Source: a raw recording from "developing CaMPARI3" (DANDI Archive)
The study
CaMPARI is a fluorescent calcium sensor that violet light converts permanently from green to red while calcium is high. It also dims reversibly on binding calcium, the opposite sign to GCaMP. To develop CaMPARI3, the authors expressed CaMPARI1 and candidate variants in mice with viral vectors and compared them by two-photon imaging of living visual cortex.

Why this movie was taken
It is one of many such recordings. Mouse phpV12-3 (P60, sex not recorded) received CaMPARI1 variant 12 by retro-orbital PHP.N virus. It was imaged at 950 nm, 110 µm deep by the recording's name, during visual stimulation of unstored type and timing. Left: fluorescence, fixed contrast. Right: same area, fall below each pixel's 85th percentile in this clip, in noise units (1 black, 16 white), so dimming is white. The clip covers 0 to 59.6 s in 150 frames, 12 raw frames averaged each (about 0.4 s), smoothed in space and time. It is a 172x172 px crop of a 512x512 field, enlarged 2-fold, placed to include the clearest local dip in the authors' traces, so not random. No scale; orientation uncertain. Motion and bleaching are uncorrected; both, stray light, vessel shadows and noise can show. No structures are labelled.

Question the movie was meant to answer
Does this variant's fluorescence change during visual stimulation, and if so where and when?

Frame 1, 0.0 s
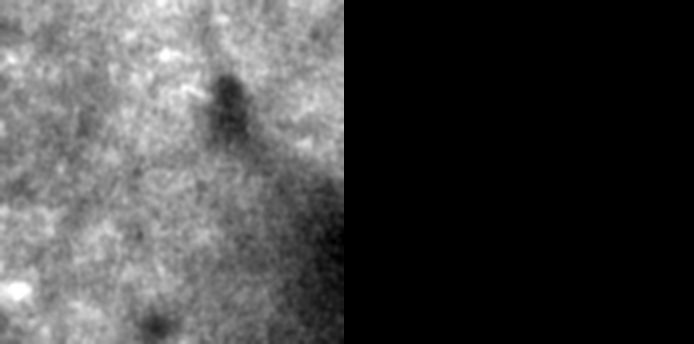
This is superficial visual cortex in a living mouse, about 110 µm down, probably near the layer 1 to layer 2 border, where the dendrites and axons of many neurons mesh into neuropil threaded by blood vessels. Virus delivered through the bloodstream made cells here produce CaMPARI1 variant 12. When a neuron fires, voltage-gated channels admit calcium, and synaptic input can add more through NMDA receptors. Calcium-bound sensor dims, then recovers as pumps and exchangers clear the ion. The experiment asks whether visual input drives such dimming here, and whether it arises in single cells or across the shared neuropil.

At this moment the sensor fills a grainy, nearly continuous mesh without clear cell outlines, as expected if fine processes contribute most of the signal. A few compact bright spots could be strongly expressing processes or small cell parts. The dark oval and the broad dim zone it runs toward are probably a vessel and its shadow, since blood carries no sensor and absorbs light; the smaller dark spot may be a vessel in cross-section or an unlabelled cell body.

The dip map is black throughout, so fluorescence sits near its upper level everywhere. That fits low resting calcium, although bleaching would also make the first frames brightest.

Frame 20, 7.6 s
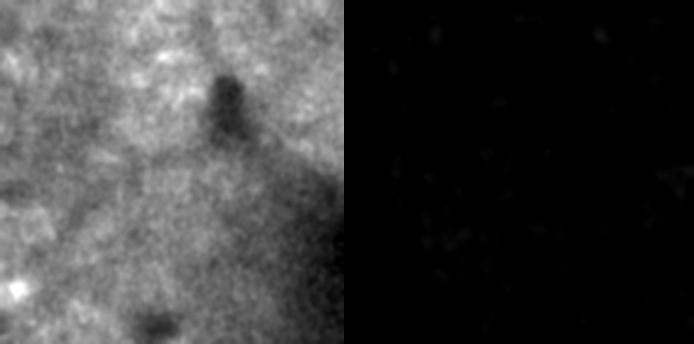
One small patch of cortex below the oval vessel probably gives a first, weak calcium response in this interval. The sensor there begins to dim at about 4.8 s, sits some 5% below its surroundings from 5.6 to 7.2 s and is recovering at 7.6 s. On the dip map it is a faint cluster barely above one noise unit, but it stays in place for about 2 s, as calcium in a neuron or a knot of its processes would, while the other faint specks come and go. Modest firing could admit this much calcium, though a single weak event is not firm evidence.

The neuropil as a whole loses about 6.6% of its fluorescence, part of it in a step near 5 s. The map hides most of this loss, because the early frames lie above its reference level. Bleaching at the start of scanning probably contributes, and a small shared calcium rise or more blood absorbing light overhead could add the step. The compact bright structure keeps most of its intensity, so it gives no sign of activity.

A thin, curved, sensor-poor path also becomes discernible in the neuropil, running away from the dark oval, clearest at 1.2 s and fainter in other frames. It is probably a capillary.

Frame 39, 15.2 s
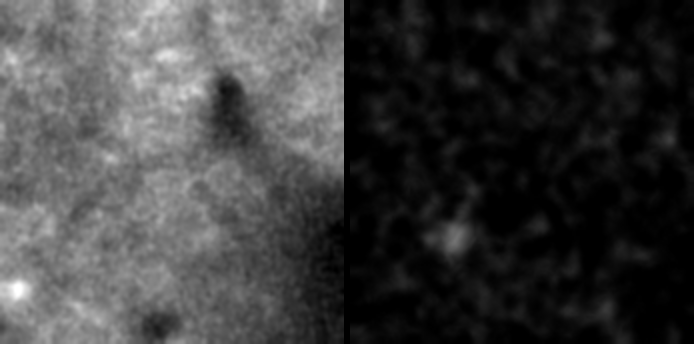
The same small patch of cortex below the oval vessel now dims far more strongly, giving the clip's first convincing local dip, probably because calcium has risen in a neuron or a cluster of its processes. The sensor there is near its upper level at 11.2 s, starts to fall by 12.4 s, stays about 10 to 11% below its surroundings from 13.2 to 14.8 s and eases slightly by 15.2 s. In the fluorescence, a bright patch beside the far end of the capillary fades to the level of its neighbours, so the sensor itself has dimmed, while neighbouring structures keep their positions. The dip has short arms at 12.8 s and a thin extension at 15.2 s, as a cell body with dendrites would, though the fluorescence shows no clear cell outline. Calcium probably entered during a burst of firing and is still being cleared.

The surrounding neuropil also dims, losing about 3% between 11.2 and 15.2 s. Its fluorescence was level from 7.6 to 11.2 s, so this step is too abrupt for bleaching alone. Shared synaptic activity could cause it, as could a slight focus shift, more blood overhead or a change in stray light. Without stimulus times, neither response can be tied to vision.

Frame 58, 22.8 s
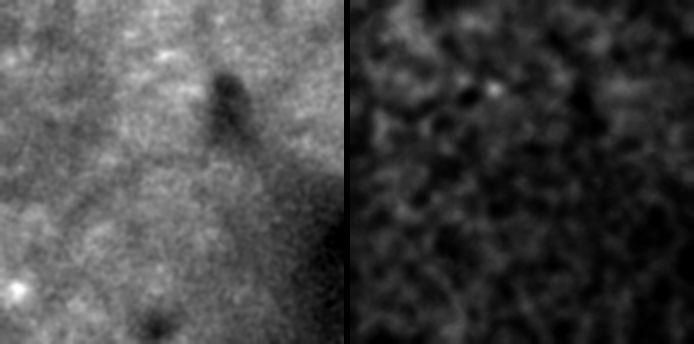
The neuron or cluster of processes that dimmed below the oval vessel has returned to baseline. Its dip is still clear at 15.2 s, about half gone by 16.0 s and within 3% of baseline by 16.8 s, with the last of the recovery by about 19 s. Such recovery argues against bleaching and fits pumps and exchangers clearing calcium after a burst of firing. It does not respond again in this interval.

From about 19.2 s the neuropil dims across nearly the whole area, losing roughly 2% by 21.6 s without outlining any cell. Shared synaptic input could raise calcium this broadly, but increased blood absorbing light overhead, stray light or a slow focus drift could look the same. In mouse visual cortex even calcium-insensitive GFP dims when gratings appear, probably through blood absorption (PMC12119086).

By 22.8 s the dimming is patchier and strongest on the side away from the broad vessel shadow. A small spot of dimming near the bright structures, directly beside one of none, holds its place from 22.4 to 24.0 s. The capillary-like path and the vessels keep their contrast, and sideways movement is too small to explain the spot. Brief calcium entry in a process is possible, but a slight change in focus could also do it.

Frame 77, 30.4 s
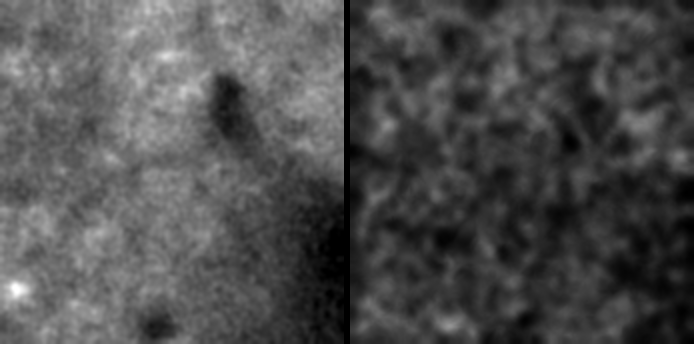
The neuropil partly recovers and then dims again as a whole, while no single neuron clearly responds. The dip map is faint at 24.0 and 25.2 s, strengthens by 28.0 s and is broadly raised at 29.2 and 30.4 s. The recovery is small, under 1% of the fluorescence, and the renewed fall is about 2 to 3%, so steady bleaching cannot explain the sequence alone. Waves of synaptic input could repeatedly raise calcium in many fine processes, but slow changes in blood volume or focus could recur too. A brief focus change is a real concern near 25 s, when the small sensor-poor spot blurs and then sharpens again, although the oval vessel keeps its width. The weaker dip in the vessel shadow says little, since few photons make it noisy.

The spot beside the bright structures fades by 26.4 s, so it still gives no firm evidence of a cell firing. A patch near the small sensor-poor spot stays weakly dimmed from 26.4 s, but barely exceeds its surroundings. The neuron or process cluster that responded earlier remains quiet, at its between-response brightness.

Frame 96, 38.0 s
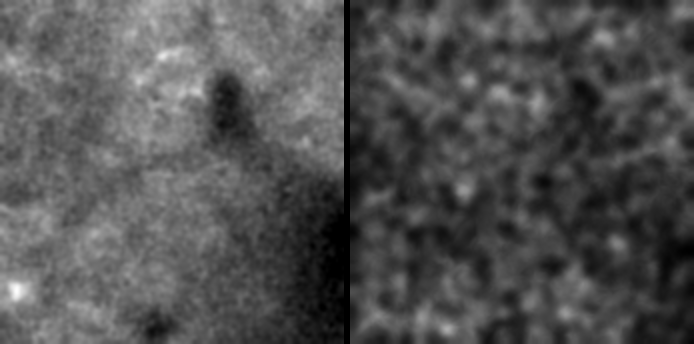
The neuropil stays modestly dimmed throughout, and no single neuron or process stands out. The dip map never returns to the near-black of 8.8 to 11.2 s, so a slow component, such as bleaching or focus drift, now probably adds to the earlier fluctuations. Lasting calcium elevation in many fine processes is possible but less likely, because the earlier responder cleared its calcium within a few seconds.

Short parallel streaks cross the neuropil at 32.8 s, and an undimmed diagonal band appears at 36.8 s in a different direction; neither lasts. Active dendrites should keep their position while calcium decays, so movement or noise explains these better.

The bright structures beside the oval vessel look like a thin, curved process at 38.0 s, while a few small dips appear nearby. The process is no sharper than before, so its shape gives no clear sign of a focus shift, but the dips barely exceed the surrounding mottle and are weak evidence of firing. The earlier responder remains quiet.

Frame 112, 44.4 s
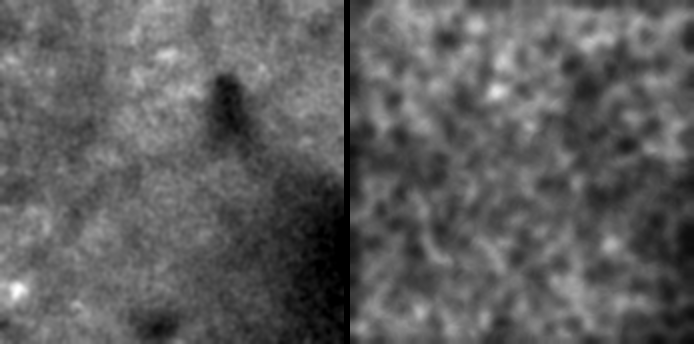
One small spot of neuropil beside the thin curved process now dims repeatedly in the same place, the place where a spot dimmed near 23 s. It is weakly dimmed at 38.0 s, strongest at 40.0 to 40.4 s, fading at 41.2 s and lost by 42.4 s, then dims again at 44.4 s. A dendrite or axon firing in short bursts could do this, with calcium cleared between them. Sideways movement is too small to produce it, but the small sensor-poor spot blurs at about 39.6 to 40.0 s, so a brief focus change could explain the strongest dip. The spot is therefore a candidate for local calcium entry, not a firm one.

The first responder also dims weakly, about 4% below its surroundings near 39.6 s, and wavers until about 42 s. This could be a small calcium rise, but it coincides with the same blurring and is close to the noise.

The wider neuropil dims more strongly at 44.4 s, after a fainter phase around 42.4 s, losing about 2 to 3% in two seconds. This is another shared fluctuation on top of the slow decline, and no cell outline emerges from it. A thin curved line of dimming at 44.4 s lies beside the first responder, where the sensor is just beginning to dim.

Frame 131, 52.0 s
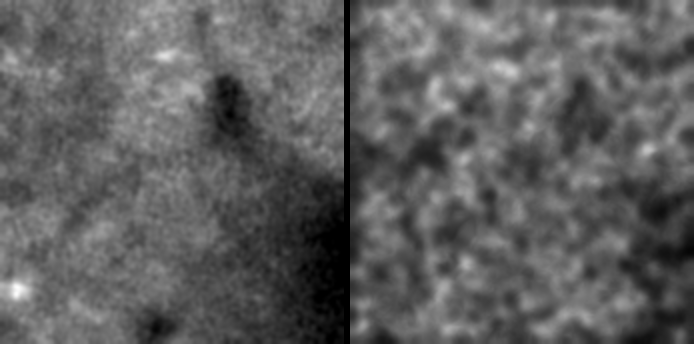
The first responder now dims strongly again, probably from calcium entering the same neuron or cluster of processes that responded near 14 s. The patch lies below the oval vessel, between the isolated bright spot and the small sensor-poor spot, and its centre matches that of the earlier dip. The sensor there starts to fall at about 44.4 s, is clearly dimmed by 45.6 s, stays about 10% below its surroundings from 46.4 to 47.6 s, and is largely recovered by 50 s. Depth and duration resemble the earlier response, although the patch is more elongated at first, as if neighbouring processes of the same cell, or a neighbour, joined in. The bright patch of sensor fades again without its surroundings losing sharpness, and sideways movement is far too small to cause the dip. A repeated, recovering dip at one fixed site fits a burst of firing followed by calcium clearance better than drift or bleaching.

The thin curved line of dimming at 44.4 s adjoins this patch, so it may be an early part of the response, though one frame cannot show that.

The spot beside the curved process dims on and off until about 50 s and remains ambiguous with focus changes. The wider neuropil stays dimmed without a clear trend. Without stimulus times, none of this can be called visually driven.

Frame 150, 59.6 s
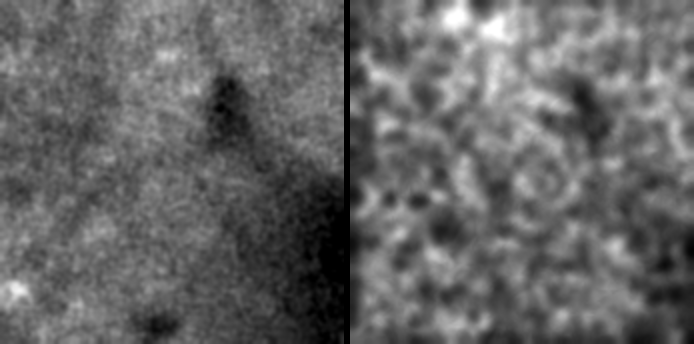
The first responder dims once more, briefly: the sensor below the oval vessel falls about 7% below its surroundings at 54.4 to 54.8 s and recovers by 56.0 s. The dip is shallower and shorter than those near 14 and 47 s but occupies the same place, so a weaker burst of firing with smaller calcium entry is the likeliest reading. The spot beside the curved process also dims again from 53.6 to 54.8 s, at its earlier location. It is small and shallow, so calcium in a fine process and a slight focus change both remain possible.

The neuropil dims as a whole between 56.0 and 57.6 s, losing about 1.5%, and then recovers slightly. Dimming looks strongest on the far side of the thin curved process from the small sensor-poor spot, but in proportion that region falls only about 1% more than the rest, and its peaks shift between frames. The two compact spots there at 59.6 s fall in the clip's noisier last frame, and a streak at 58.4 s does not last, so none is firm evidence of firing. Over the minute the curved process fades no more than the tissue, and the isolated bright spot less, so they give no special sign of lost focus; bleaching may account for much of their slow loss.

Across the minute, the recurring dips at this one site are the best evidence of calcium-driven dimming. Without stimulus times, they could still be spontaneous activity.

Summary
In this living visual cortex, CaMPARI1 variant 12 fills a dense neuropil around sensor-poor vessels. Firing and synaptic input let calcium into neurons, the bound sensor dims, and pumps and exchangers restore it. One compact patch below the oval vessel, between the isolated bright spot and the small sensor-poor spot, dims and recovers repeatedly. It falls about 5% below its surroundings at 5.6 to 7.2 s, 11% near 14 s, 10% near 47 s and 7% near 54.6 s, with a doubtful 4% near 39.6 s. The two strong dips each last about 4 s and recover within a few seconds. This probably reports calcium in one neuron or cluster of processes. The whole field meanwhile loses about 18% of its fluorescence, fastest in the first 7 s, in steps of a few percent with plateaus or small recoveries between. Bleaching probably explains much of the slow loss; shared calcium, blood absorption or focus could add the steps.

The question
The movie answers this partly. Fluorescence does change, and the clearest calcium-like change is at one site: strong dips from about 12.4 to 16 s and 44.8 to 49 s, with weaker ones near 6 and 54.6 s. All four go deeper than any local dip elsewhere in the field, and sideways movement is too small to cause them. In other work some CaMPARI1 neurons dim during drifting gratings (PMC9871923), so a visual response is plausible. Nothing here shows that vision caused it, since stimulus times are not stored. A small spot beside the curved process also dims recurrently but may reflect focus. Broad dimming cannot be separated from blood, drift or bleaching. The crop was chosen for a dip, so it cannot show how common responses are.

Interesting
1. The responder's four clear dips start at about 4.8, 12.4, 44.4 and 53.6 s, close to an 8 s grid. A published CaMPARI protocol shows eight grating directions for 4 s each with 4 or 8 s of grey, five times over (PMC9871923); with 4 s of grey that is 320 s, and this recording lasts about 321 s. If it was used here, the two strong dips, 32 s apart, could be opposite directions of one preferred orientation. This is a guess from few events. Stimulus times, or averaging this site over the five cycles, would test it.

2. The field also tends to fall about every 8 s, near 5, 12, 20, 28, 44 and 52 s, by 1 to 3% at the clearest steps. This could be shared synaptic calcium or blood volume: calcium-insensitive GFP also dims in visual cortex when gratings appear (PMC12119086). I am unsure, since the rhythm is only moderately above chance. A calcium-insensitive second fluorophore, with vessel, pupil and locomotion tracking, would help.

3. The responder's strong dips have similar depth and duration but slightly different outlines, rounder near 14 s and more elongated near 46 s. Different dendrites, or a neighbouring cell, might have joined in; noise could also reshape so small a patch. I have low confidence. A higher-magnification, motion-corrected recording over many responses would test it.

